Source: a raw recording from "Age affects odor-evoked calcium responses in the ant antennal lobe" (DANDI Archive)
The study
The authors image calcium in the antennal lobe of living clonal raider ants (Ooceraea biroi) to ask whether odour coding differs between young, nurse-like ants (about two weeks old) and older, forager-like ants (about two months old). They give five general odorants, two alarm pheromones or paraffin oil solvent; odours are at 3% or 48%.

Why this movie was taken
It is one of many trials, not chosen for what it shows. A 61-day-old worker received 3% 3-hexanone, a general odorant, triggered from 2.4 to 7.4 s. GCaMP6s (brighter when calcium rises) is in Orco-positive olfactory sensory axons in the glomeruli of the right antennal lobe. Top row: mean of 4 planes 25-70 µm deep; bottom: 4 planes 85-130 µm deep. Left: fluorescence, with separate contrast per row. Right: change from the first 3 volumes (dark grey none, brighter a rise, black a fall). Up is lateral, right anterior, though the picture may be rotated or mirrored. 40 volumes, 1.21 s apart, 0-47.18 s; 0.385 µm pixels. Only 8 of 33 planes are used, so some glomeruli are missed. Planes were aligned in x and y only; depth shifts can cause flicker or mottling, and bleaching slow dimming.

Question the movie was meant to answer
Does calcium in the antennal lobe change around this odour, and if so where and when?

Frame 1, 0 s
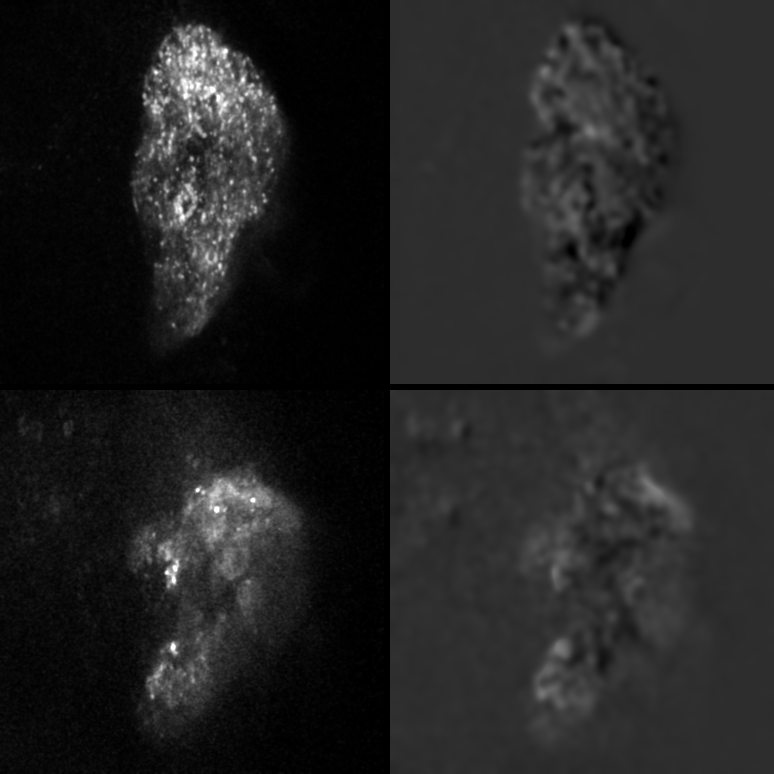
The filmed tissue is the ant's first olfactory relay, just before odour arrives. Sensory neurons in the antenna express an odorant receptor together with its co-receptor Orco, and their axons end in the antennal lobe. In insects generally, axons sharing a receptor converge on the same glomerulus, where they excite projection neurons and local interneurons; clonal raider ants have roughly 500 glomeruli. When an odour opens the receptor channels, spikes reach the terminals, calcium enters and transmitter is released. GCaMP6s reports that presynaptic calcium only; the downstream neurons are unlabelled. The test is whether 3-hexanone recruits a few glomeruli or many in this older worker.

At rest, the superficial lobe is packed with fine bright puncta, probably axonal varicosities and terminals, whereas deeper down a few rounded glomeruli emerge from hazier neuropil. Resting brightness mixes indicator amount, axon density and basal calcium, so the brightest spots need not be the most active.

The change map already shows a pale rim on the deep lobe and a paler patch at its medial end, next to dark areas. With no odour yet, these paired rises and falls more likely reflect small tissue or depth shifts than firing, though spontaneous activity is possible. A real response should exceed this mottling and fill a glomerulus.

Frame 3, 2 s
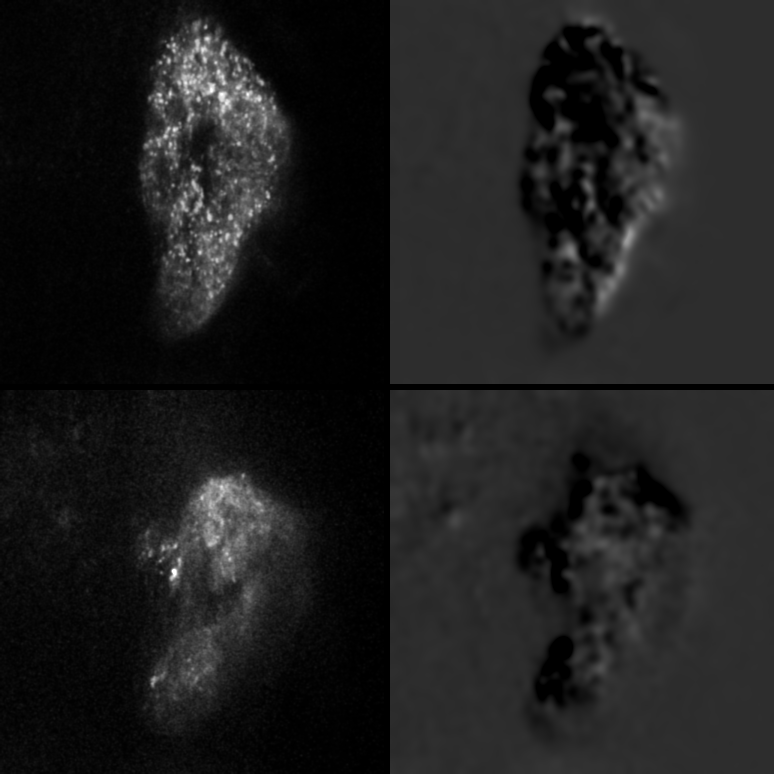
The brain has shifted inside the head, and nothing here yet reads as an odour response. In the superficial lobe, a central gap between the axon bundles widens and the puncta around it rearrange. The brightest deep puncta vanish or fade while the glomerular neuropil beside them looks slightly clearer. Falling calcium could dim terminals, but it would not swap one set of structures for another within about a second. The signal also rises in a thin strip along the anterior-medial border and falls laterally, as expected if tissue slid sideways and in depth. Muscle contraction, gut movement or haemolymph pressure could be responsible.

This volume coincides with the odour trigger, so little or no odour has probably reached the receptors. It also belongs to the three-volume baseline: the pale deep rim and medial patch noted at 0 s are now black, so they were partly this displacement in reverse. Later apparent rises at these sites need caution.

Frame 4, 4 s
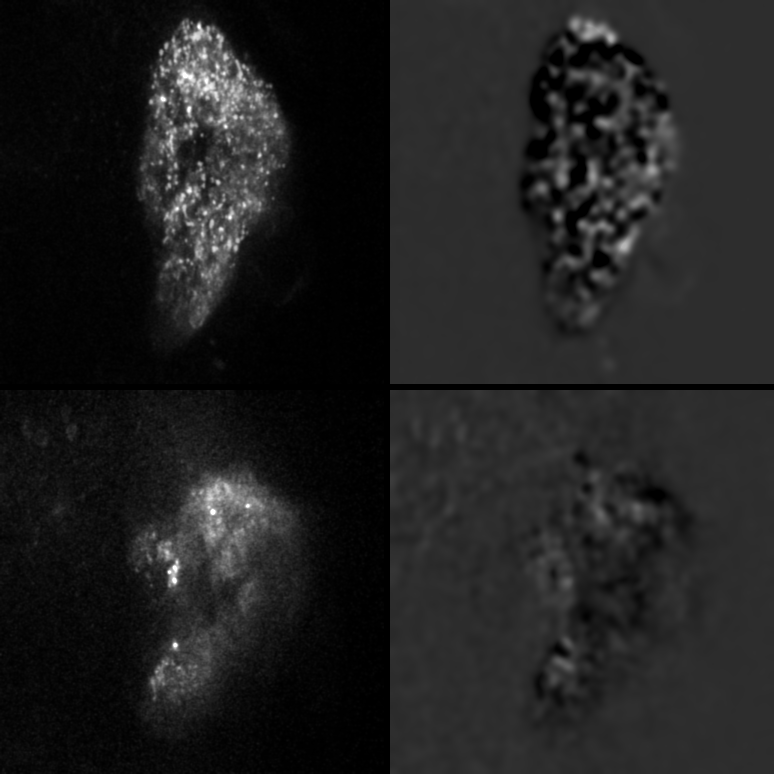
The deep lobe is settling back towards its starting position, and the sensory terminals still show no convincing response about a second after the odour trigger. The puncta on its posterior side and near its medial end, lost at 2 s, are back, and most of the black patches there have faded to weak, paired light and dark spots. Such quick recovery of the same structures supports tissue movement over a real drop in calcium.

The superficial lobe has not settled: its puncta are rearranged again, the central gap has changed shape, and rises and falls are finely intermixed. Its lateral tip is now brighter than baseline. This could be early calcium entry, but the tip's outline has also shifted, so displacement is more likely.

Spikes reach the lobe in milliseconds and GCaMP6s rises within hundreds of milliseconds, so the main unknown is when odour reached the antenna. A true response should persist within one glomerulus in the next volumes.

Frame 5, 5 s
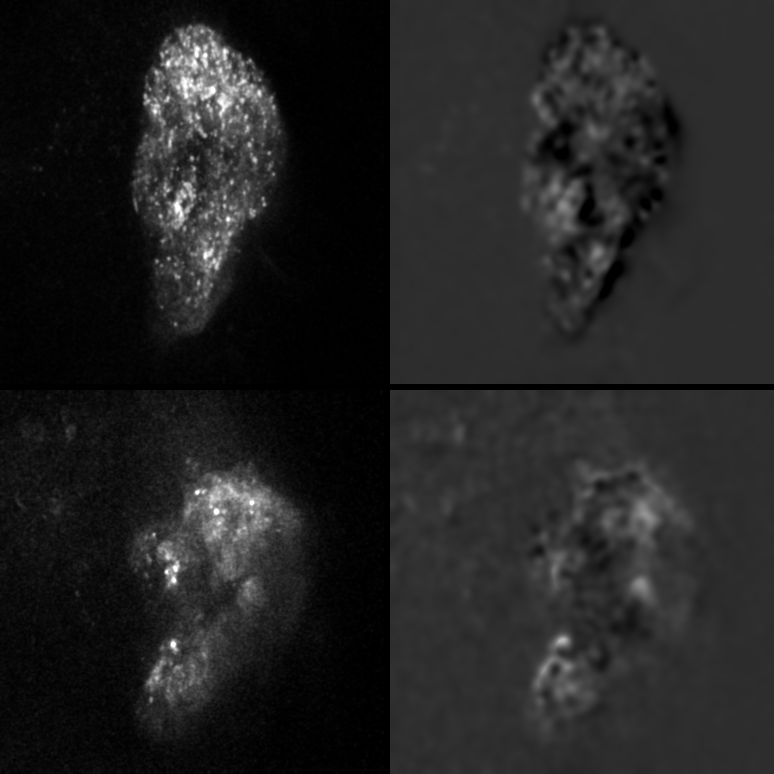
The first candidate odour responses appear about 2.4 s after the trigger, in the anterior deep lobe. A compact, rounded patch of neuropil midway along the anterior side and a broader anterolateral patch both brighten by roughly 30-40% over baseline, having shown no clear rise at 4 s. The deep lobe is back almost exactly where it was at 0 s, so these rises are unlikely to come from a new plane alone. Filling glomerulus-sized areas without an equally dark partner, they fit calcium entering the converging terminals of a few receptor types.

A smaller rise just posterior to the anterolateral patch is less certain. The medial rise is mixed with dark spots and follows puncta, so movement probably contributes there.

The superficial lobe has also returned close to its starting position. The dark strip on its anterior-medial border is mostly a baseline effect: at 2 s the lobe had slid anteriorly by about 2 µm and that volume is part of the baseline. A posterior cluster of terminals looks brighter, but beside a dark patch, so it is ambiguous. The lateral tip's brightness has gone, supporting displacement. Persistence will decide whether the deep patches are responses.

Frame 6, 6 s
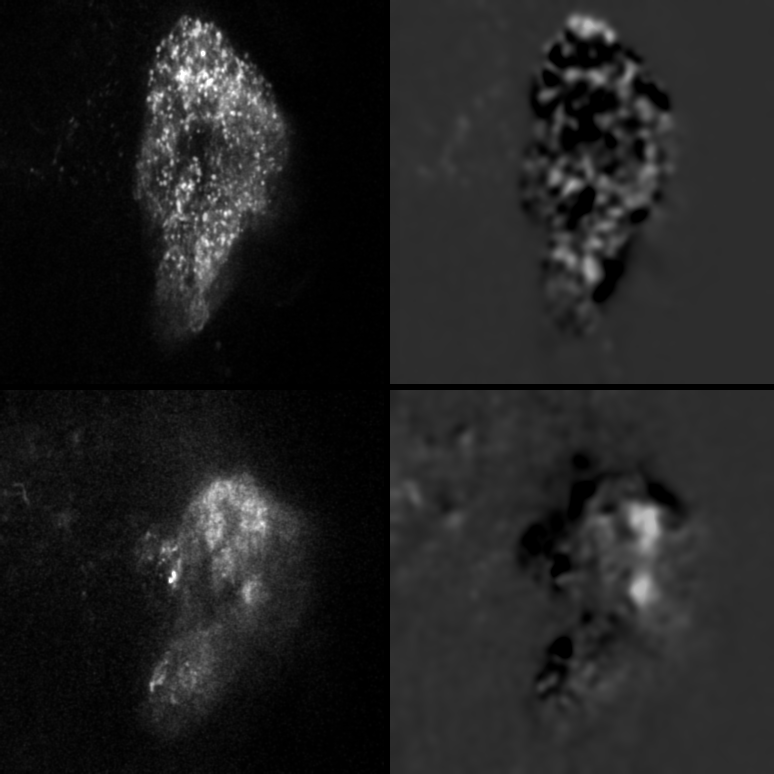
Sensory terminals in two parts of the anterior deep lobe are now probably responding to 3-hexanone, while the odour valve is still open. The rounded mid-anterior patch from 5 s has persisted and brightened, and the broader anterolateral rise has sharpened into a stronger, irregular patch, perhaps several adjoining glomeruli. This fits calcium building up in terminals of a small set of receptor types, as repeated spikes add calcium and slow GCaMP6s accumulates signal.

The brain has also shifted again: the deep lobe's puncta are largely lost posteriorly and medially, much as at 2 s, and these places turn black. The medial rise at 5 s has reversed, so it was mostly displacement. Compared with the similarly shifted 2 s volume, both anterior patches are still about 75-80% brighter, which strongly favours calcium over a change of plane.

Outside the lobe, a chain of thin, beaded fibres on its posterior side, almost invisible at rest and faintly brighter at 5 s, now stands out. They lie about 30 µm from the lobe and are probably sparsely labelled neurites whose calcium is rising too. In mosquitoes some Orco-positive axons end outside the antennal lobe (PMC5063964), but what these fibres are in the ant cannot be told here.

In the superficial lobe, the bright lateral tip above a dark band again looks like sliding, so any response there remains hidden.

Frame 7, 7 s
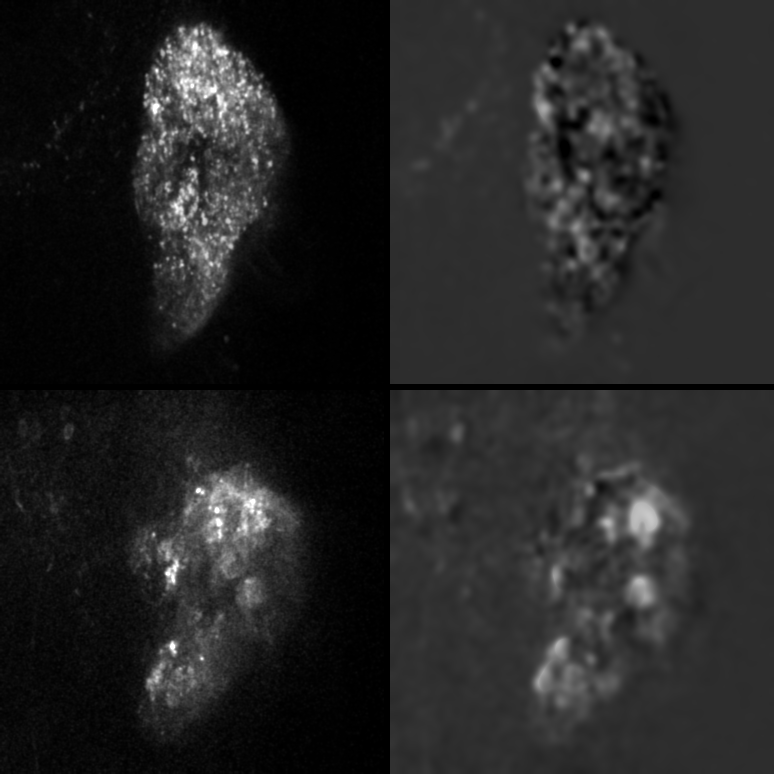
Sensory terminals in the two anterior parts of the deep lobe keep their raised calcium as the odour pulse nears its end, now strong evidence for a response to 3-hexanone. The lobe has moved back: its posterior and medial puncta have reappeared and the black patches have mostly gone, yet both anterior rises remain. The mid-anterior one now fills an evenly bright, rounded glomerulus. The anterolateral rise has tightened into one compact, rounded patch and climbed to about 90% above baseline, so several adjoining glomeruli now look less likely; its irregular outline at 6 s was probably partly displacement. Sustained calcium suggests that these receptor neurons are still firing, although slow GCaMP6s decay would also prolong the signal.

A third, smaller site just posterior to the anterolateral patch has joined them. It has risen by about half relative to the 0 s volume, whose position this one closely matches, and was already slightly raised at 5 and 6 s, so a neighbouring glomerulus is probably responding too.

The beaded fibres posterior to the lobe are now at their brightest so far, with about six times their pre-odour contrast. The medial end brightens together with its returning puncta, as at 5 s; because the baseline includes the displaced 2 s volume, their return alone can look like a rise.

The superficial lobe's lateral-tip brightness has gone, leaving fine mottling and no clear glomerular response.

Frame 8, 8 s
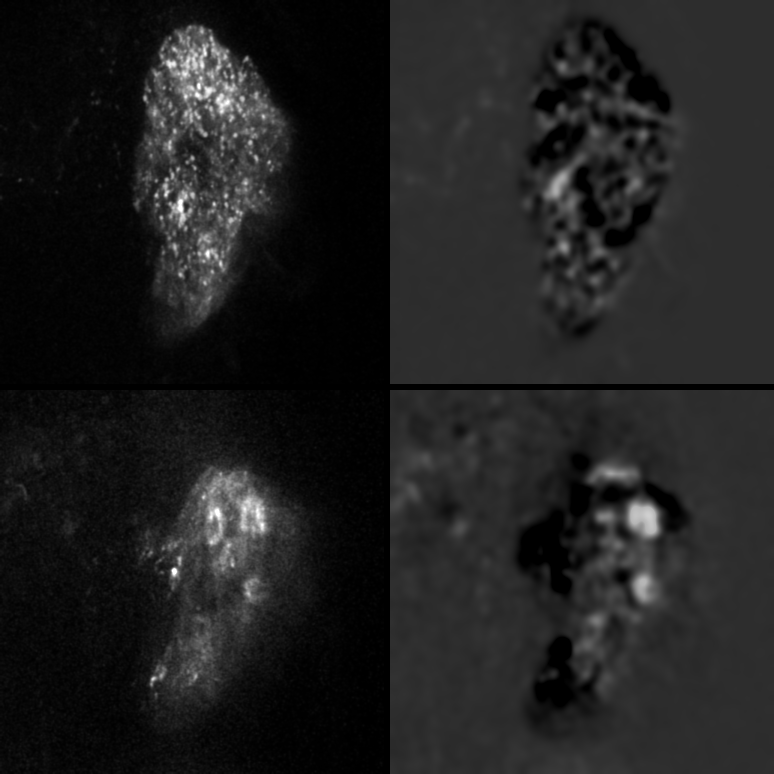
Sensory terminals in both strongly responding deep glomeruli still hold raised calcium about a second after the odour valve closed. Odour lingering at the antenna, continued receptor-neuron firing, or slow calcium clearance and GCaMP6s decay could each explain this. The brain has moved again: the posterior and medial puncta are mostly lost and their sites turn black, so the medial rise at 7 s was largely displacement. Both anterior rises survive this shift too, which strengthens the case for calcium. The mid-anterior one looks narrower, but it now borders a dark spot, so this is not yet decay.

At this position, the anterolateral glomerulus and its posterior neighbour appear as bright, partial rings. In honeybees, sensory axons end in the outer cortex of each glomerulus and not in its core (PMC3807565), which would give this pattern. The neighbour's ring was already visible at rest in the similarly shifted 2 s volume, and it is now only about a fifth brighter, so its response looks weaker in this cut than at 7 s.

The beaded fibres outside the lobe are fainter than at 7 s but still clearly above rest. The lateral strip beside dark patches, and the superficial lobe's mixed rises and falls, fit sliding tissue.

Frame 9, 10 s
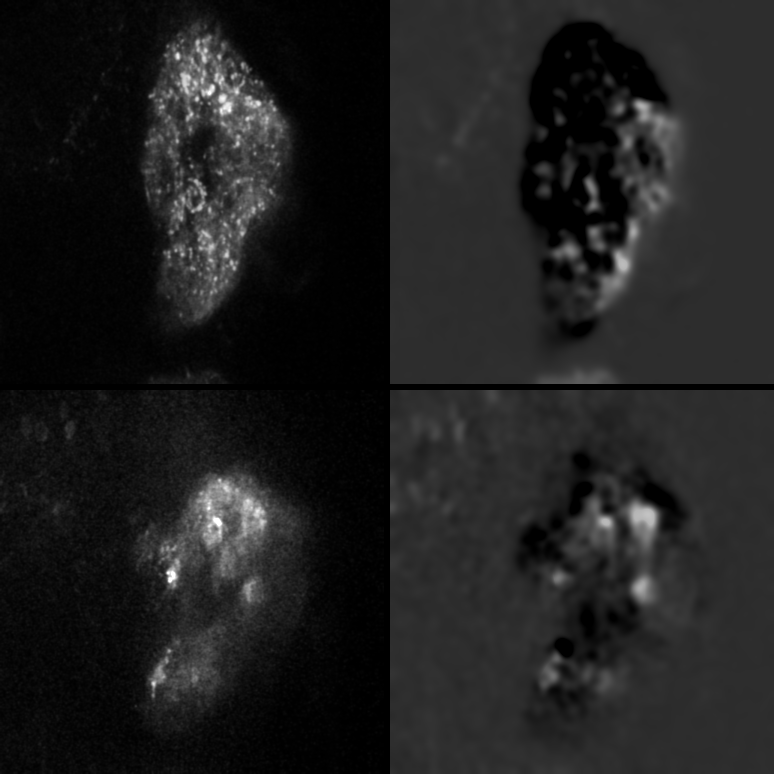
The superficial lobe makes its largest movement so far just over two seconds after valve closure, yet both main responding deep glomeruli stay above baseline. The mid-anterior one remains a compact bright spot. The anterolateral one looks slightly dimmer and less even, with a tail reaching toward the other. Its calcium may be starting to clear, but displacement could also do this.

The neighbour just posterior to the anterolateral glomerulus is raised again. It is about 60% brighter than in the similarly shifted 2 s volume, so although the rise centres on one bright spot, returning puncta do not explain it; a third, smaller glomerular response is likely.

In the superficial lobe, puncta thin out, the central gap opens and a ring-shaped glomerular outline appears, so these planes probably now cut a different depth. The lateral and posterior regions turn black while the anterior border brightens: an anterior slide of about 2 µm plus a depth change, rather than receptor neurons being inhibited across half the lobe. Labelled tissue also enters at the medial edge, possibly the opposite lobe, which also points to movement.

Deep posterior and medial puncta return and brighten, as they did at 5 and 7 s, so neither is a secure response.

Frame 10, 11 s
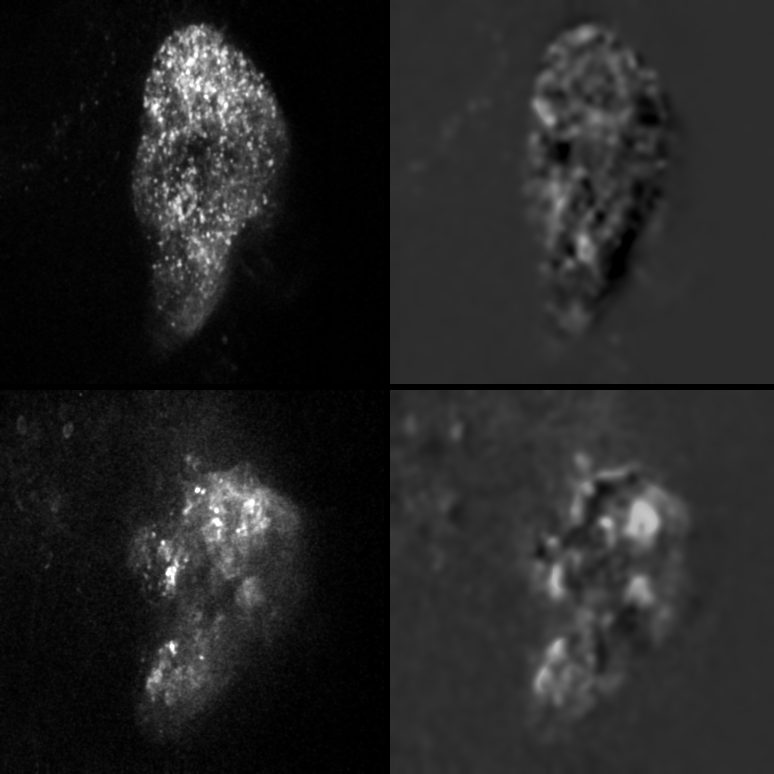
Sensory terminals in the anterolateral deep glomerulus still hold strongly raised calcium about 3.5 s after the valve closed. The patch is compact and rounded again, back near 90% above baseline, and its tail has gone, so the possible dimming at 10 s was mostly displacement rather than calcium clearing. Its posterior neighbour keeps the rise seen at 7 and 10 s, about 60%, through this swing of the brain, which makes a third responding glomerulus convincing. The mid-anterior glomerulus stays above baseline but looks broader and dimmer than at 10 s; its calcium may be starting to fall, though a different depth could blur it too. In other neurons GCaMP6s signals decay over about a second or a few, so rises this long probably include continued firing or lingering odour.

The brain has swung back. The superficial lobe's dense puncta refill its central gap, the blackness across half of it is gone, and the tissue at the medial edge has left, confirming movement rather than inhibition. The anterior-medial strip is dark again because the lobe has returned to its starting position while the baseline includes the anteriorly displaced 2 s volume. The beaded fibres outside the lobe remain well above their resting brightness. Deep posterior and medial rises again follow returning puncta, so they remain insecure.

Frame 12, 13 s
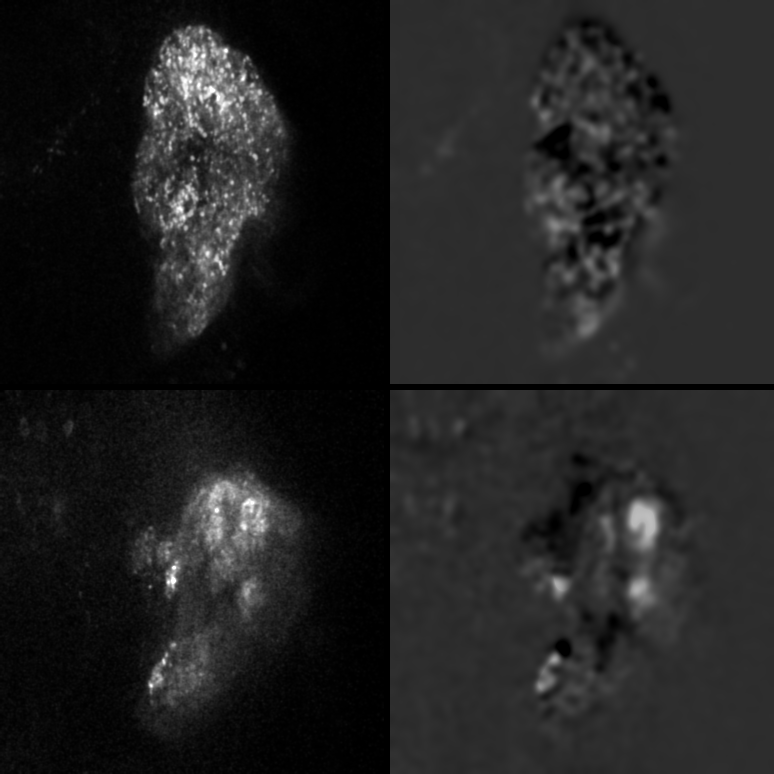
Sensory terminals in the responding deep glomeruli still hold raised calcium nearly 6 s after the valve closed, longer than GCaMP6s decay alone would readily explain. Lingering odour or continued receptor-neuron firing is therefore likely; in flies, some receptor axons likewise show calcium that outlasts a 10 s odour pulse (PMC5960692). The anterolateral rise stays strong, about 80% above baseline, and now forms a hook around a dimmer centre. It matches a ring of labelled neuropil, supporting the idea that active terminals lie mainly in the glomerular rim, though sectioning at another depth could also expose the ring. Its posterior neighbour stayed strong at 12 s and dims at 13 s as the plane shifts, much as it did at 8 s.

The mid-anterior rise faded a little further while the lobe held its 11 s position, then brightened and tightened as the brain shifted again. That rebound is more likely a change of plane than renewed firing, so its decay cannot be timed confidently.

The shift removes posterior and lateral deep puncta, leaving black patches, and the broad medial rise shrinks to a few puncta beside a dark spot. The superficial lobe shows mixed mottling and a brighter medial tip, with no clear glomerular response; the beaded fibres posterior to it are still bright.

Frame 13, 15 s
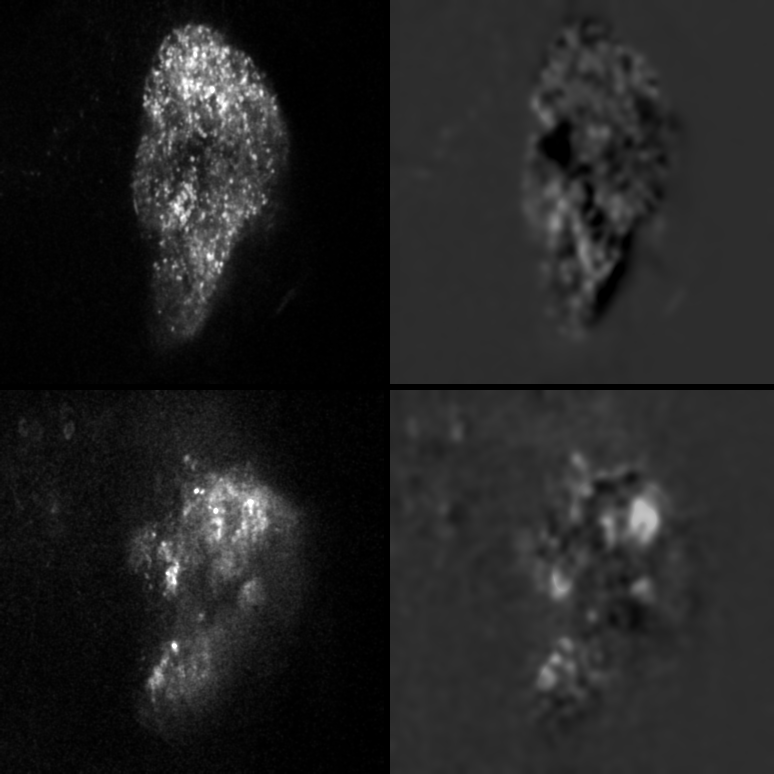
The anterolateral and mid-anterior glomeruli may be starting to differ about 7 s after valve closure. Sensory terminals in the anterolateral one still hold strongly raised calcium, although the patch is slightly smaller and its dim centre has shrunk to a notch, probably because the plane cuts its rim differently. Its posterior neighbour is up again, at about 40%. The mid-anterior rise has shrunk and dimmed while its rounded glomerulus remains visible, so calcium there could be clearing. It also weakened at 11 s, when the lobe was in a similar position, so one low volume is not enough to separate clearance from depth. If the difference lasts, the receptor types may stop firing at different times.

The deep lobe has swung back: posterior and lateral puncta return and their black patches largely disappear. One posterior spot stayed bright through this swing, but it coincides with bright puncta and remains insecure.

The superficial lobe is close to its starting position, and its dark anterior-medial strip again reflects the displaced 2 s baseline volume. A black posterior patch persists; displaced terminals are likelier than inhibition, but neither is proven. The beaded fibres outside the lobe are fading.

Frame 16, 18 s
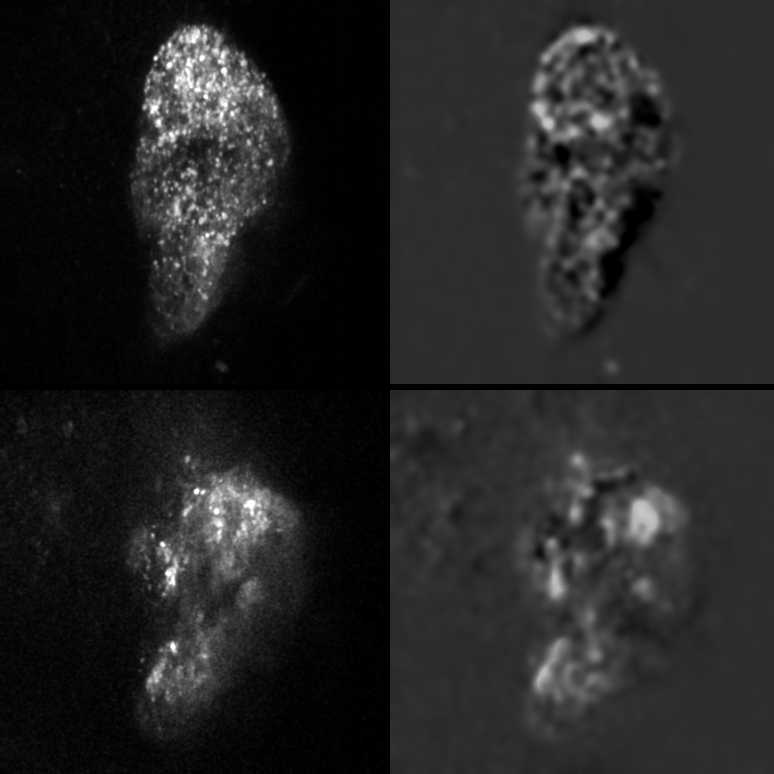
Sensory terminals in the anterolateral deep glomerulus still hold strongly raised calcium more than 10 s after the valve closed, so continued firing or lingering odour remains likelier than slow GCaMP6s decay. Its rise changed from a ring to a dimmer, uneven patch, then to a nearly filled one, with a fainter halo on the anterior side. Such quick reshaping suggests different cuts through one glomerulus rather than new recruitment. Its posterior neighbour stays about 40% above baseline through all three volumes, despite these changes of cut.

The mid-anterior rise rebounded about a second after 15 s, then shrank to a weak, rounded patch. Calcium there may be waning, but tissue depth strongly affects its apparent strength.

The beaded fibres outside the lobe have faded almost to their resting level by 18 s, so their calcium has cleared while the two lateral glomeruli stay active.

The broader medial rise still follows visible puncta and remains insecure. In the superficial lobe, the central gap reopens and puncta shift, indicating another brain movement. Its black posterior patch has shrunk during these shifts, favouring displaced terminals over inhibition.

